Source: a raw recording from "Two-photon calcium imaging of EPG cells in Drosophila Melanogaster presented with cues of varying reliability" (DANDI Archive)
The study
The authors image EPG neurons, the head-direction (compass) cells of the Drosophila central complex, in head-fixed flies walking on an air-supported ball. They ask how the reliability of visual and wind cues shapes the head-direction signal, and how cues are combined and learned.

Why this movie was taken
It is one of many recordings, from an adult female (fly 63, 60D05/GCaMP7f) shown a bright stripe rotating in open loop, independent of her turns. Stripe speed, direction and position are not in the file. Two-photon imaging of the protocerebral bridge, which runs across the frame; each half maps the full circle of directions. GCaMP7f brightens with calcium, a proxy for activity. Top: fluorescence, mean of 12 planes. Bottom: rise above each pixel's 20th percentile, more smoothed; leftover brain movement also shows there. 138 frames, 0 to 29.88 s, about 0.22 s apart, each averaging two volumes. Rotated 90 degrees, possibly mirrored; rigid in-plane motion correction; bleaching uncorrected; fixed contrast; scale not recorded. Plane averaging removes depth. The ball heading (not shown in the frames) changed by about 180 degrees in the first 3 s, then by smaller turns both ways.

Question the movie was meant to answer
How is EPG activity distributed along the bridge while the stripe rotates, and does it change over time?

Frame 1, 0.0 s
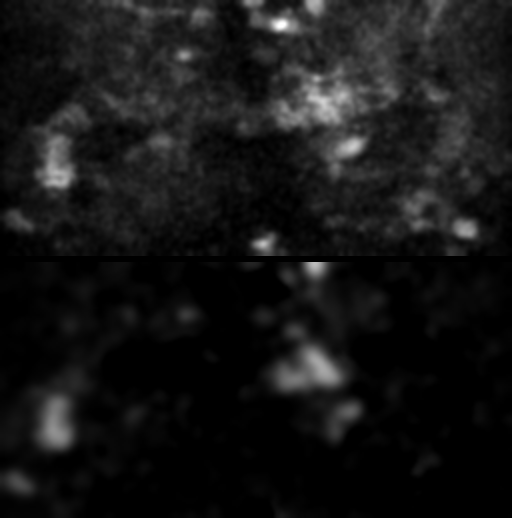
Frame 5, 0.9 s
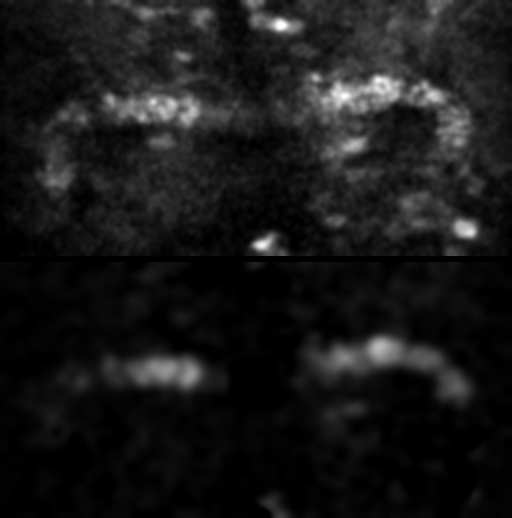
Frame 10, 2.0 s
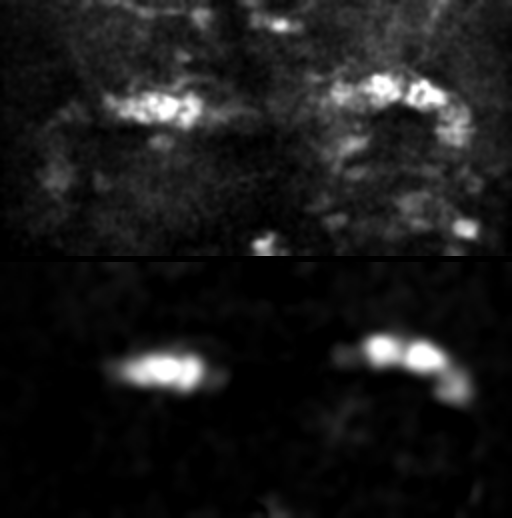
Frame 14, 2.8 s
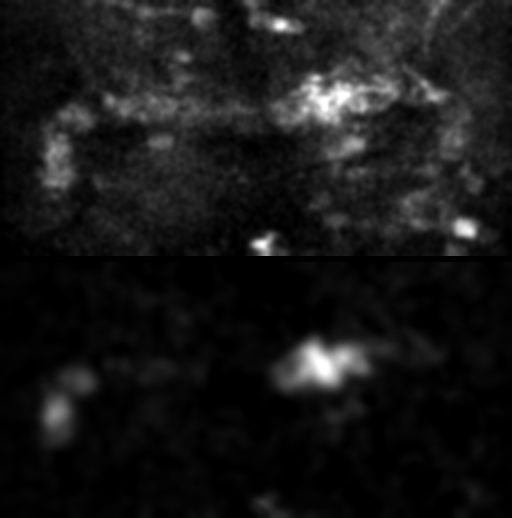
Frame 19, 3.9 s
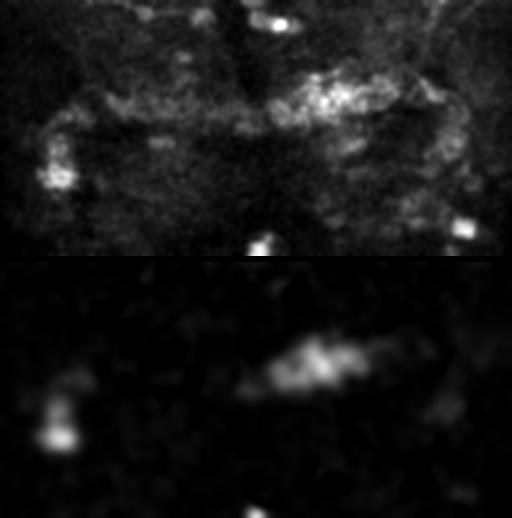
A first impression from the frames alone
The bump leaves on the later cycle's schedule but takes the opposite route round the ring. Seen: from 0.0 to about 1.3 s both copies slide without wraparound, opposite to all later travel, then stop at a direction later cycles also use, and reverse at about 2 s. In the kymograph the near-midline glomeruli fall silent at about 4.6, 8.4, 12.2, 16.1, 20.0, 23.9 and 27.6 s (read by eye). Stepping back 3.9 s gives about 0.7 s, and the first silencing is at roughly 0.9 s. So the departure also roughly fits the cycle, not only the destination. From the background and notes: the fly's one large turn, about 119 degrees, falls in this second. Inference: the visual cue may have set when and where the bump went while self-motion chose the way round, which would show the two inputs controlling different parts of one update. A coincidental self-motion shift, or a change in the stripe at the start, remains possible because stripe position is missing and this happened once.

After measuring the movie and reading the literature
Compass bump's one backward trip during a turn
Once, in the first second of this recording, while the fly made its one large turn, its compass signal went backward round the ring yet changed places on about the same timetable as the seven later stripe-locked laps, and then it followed those laps.

A fly's compass is a bump of activity that its own turning and what it sees can both move. Here a stripe circles the fly regardless of its turns, and from about 1.5 s the bump circles too, one lap every 3.9 s. The question is the opening. The tests that would settle its cause, a stripe log, faster heading data and repeated large turns, are not available, so what follows about cause is inference from one event.

What is seen: in the first 1.5 s both copies of the bump move about 160 degrees opposite to the later laps, then turn back. By route index this is 1 of 8 transitions; none of the other seven is positive, though two or three are nearly ambiguous in direction. Four crossings agree with the later timetable to about 0.1 s, but they belong to one event. The trip begins as a slide, yet midway a second patch grows at the destination, so it ends partly as a handover. Steady landmarks and agreement of the halves rule out drift; averaging two volumes limits only how finely slide and handover can be separated.

The simplest cause is self-motion. The wind movie shows that when ball heading falls the bump rises, and the size is right: 119 degrees turned against about 133 in the first second. The bump starts within 20 degrees of the stripe-locked position, slips a full relative lap and rejoins it. No visually chosen destination is needed.

Several measurements go against this. Six of six later turns of 30-55 degrees per second left this bump within about 5 degrees of its cycle. In fly 64's first second the bump lay behind where its turn predicts, and fly 65 gave mixed signs and loose sizes. A minimal model fits the opening and the later locking together only in a narrow range, peaks late, and was started from a larger gap than direct decoding supports. A weaker or absent stripe at the start would ease these conflicts; the same fly's other file shows early rhythmic activity, which argues against that without excluding it.

The reader's idea, vision setting time and place and turning choosing the route, is compatible with the timetable and the second patch. Later transitions neither support nor fairly test it, because their turns were small. None of five other movies repeats the event, and none offers an equal test.

Self-motion and visual control of this bump are both established. The source text read describes no route effect, but its Extended Data could not be seen, and several key papers could not be opened. I conclude: a real single event, probably ordinary integration followed by visual recapture.

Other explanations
(a) Reader's reading: vision set when and where, self-motion the route (about 15%). For: schedule match, unique route index (1 of 8), a second patch growing at the visual destination while the slide is under way. Against: the distance is explained by turning alone; no relation between route and turn in later transitions (rho -0.20, p 0.70, n = 6; all seven with heading data rho -0.50, p 0.25). Those turns were 24 deg or less, so the test is weak.
(b) Stripe static, absent or moving otherwise before about 1.5 s (about 20%). For: no log; later turns barely move the bump, so a weaker cue at the start would explain the difference. Against: the transfer and the starting phase fit the cycle; the same fly's other file has peaks at 0.65 and 1.96 s, mean spacing 1.91 s, although one near 3.5 s is missing and this is another trial.
(c) Instability or chance choice between nearly opposite directions (about 5%). For: 2 or 3 of 7 later legs are near-ambiguous. Against: sign and size match the turn.
(d) Motion artefact or decoding wrap: very unlikely.
The chance of the schedule match under self-motion alone was not computed; a uniform guess is about 5%, but a bump that starts near the cycle's position makes it less surprising.

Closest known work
Nearest opened: PMC5440168: P-EN neurons move the E-PG bump with turns, and it cites earlier work that cue jumps reset the bump. Same: both ingredients. Different: mostly darkness; no counter-rotating conflict in the passages read. What is left as new: one example of a stripe-locked schedule with the opposite route during a large turn.
PMC12321575 (opened): same dataset; EPG neurons receive both inputs, and cue shifts may or may not move the bump. Different: no route reported in passages read.
PMC11365315 (opened in part): ring-attractor model of conflicting self-motion and external cues. Different: simulation; route of update not found in passages read.
PMC10060160 (abstract only): mouse head-direction cells during drift and reorientation.
PMC4704792, PMC7753972, PMC8115876, PMC9992764: tried, not in the open collection; they may hold open-loop or jump examples, so absence from print is not shown.

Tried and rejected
PCA phase unwrapping gave false back-and-forth in other6 and no ring in other5; replaced by anatomical phase. Peak detection in other5 first found none because the prominence was too high; redone. Offset against turn: nothing in main; other6 rho about -0.25, p 0.24, with one sign-consistent case (+62 deg turn at 20-21 s, offset -57 deg half a second later). Route index against turn: not significant. Fly 65 movies decode poorly (left half largely missing). A constant-K model fits opening and later locking together only in a narrow range. Not run: window sensitivity of the route index, chance rate of the schedule match, model at the measured start offset.

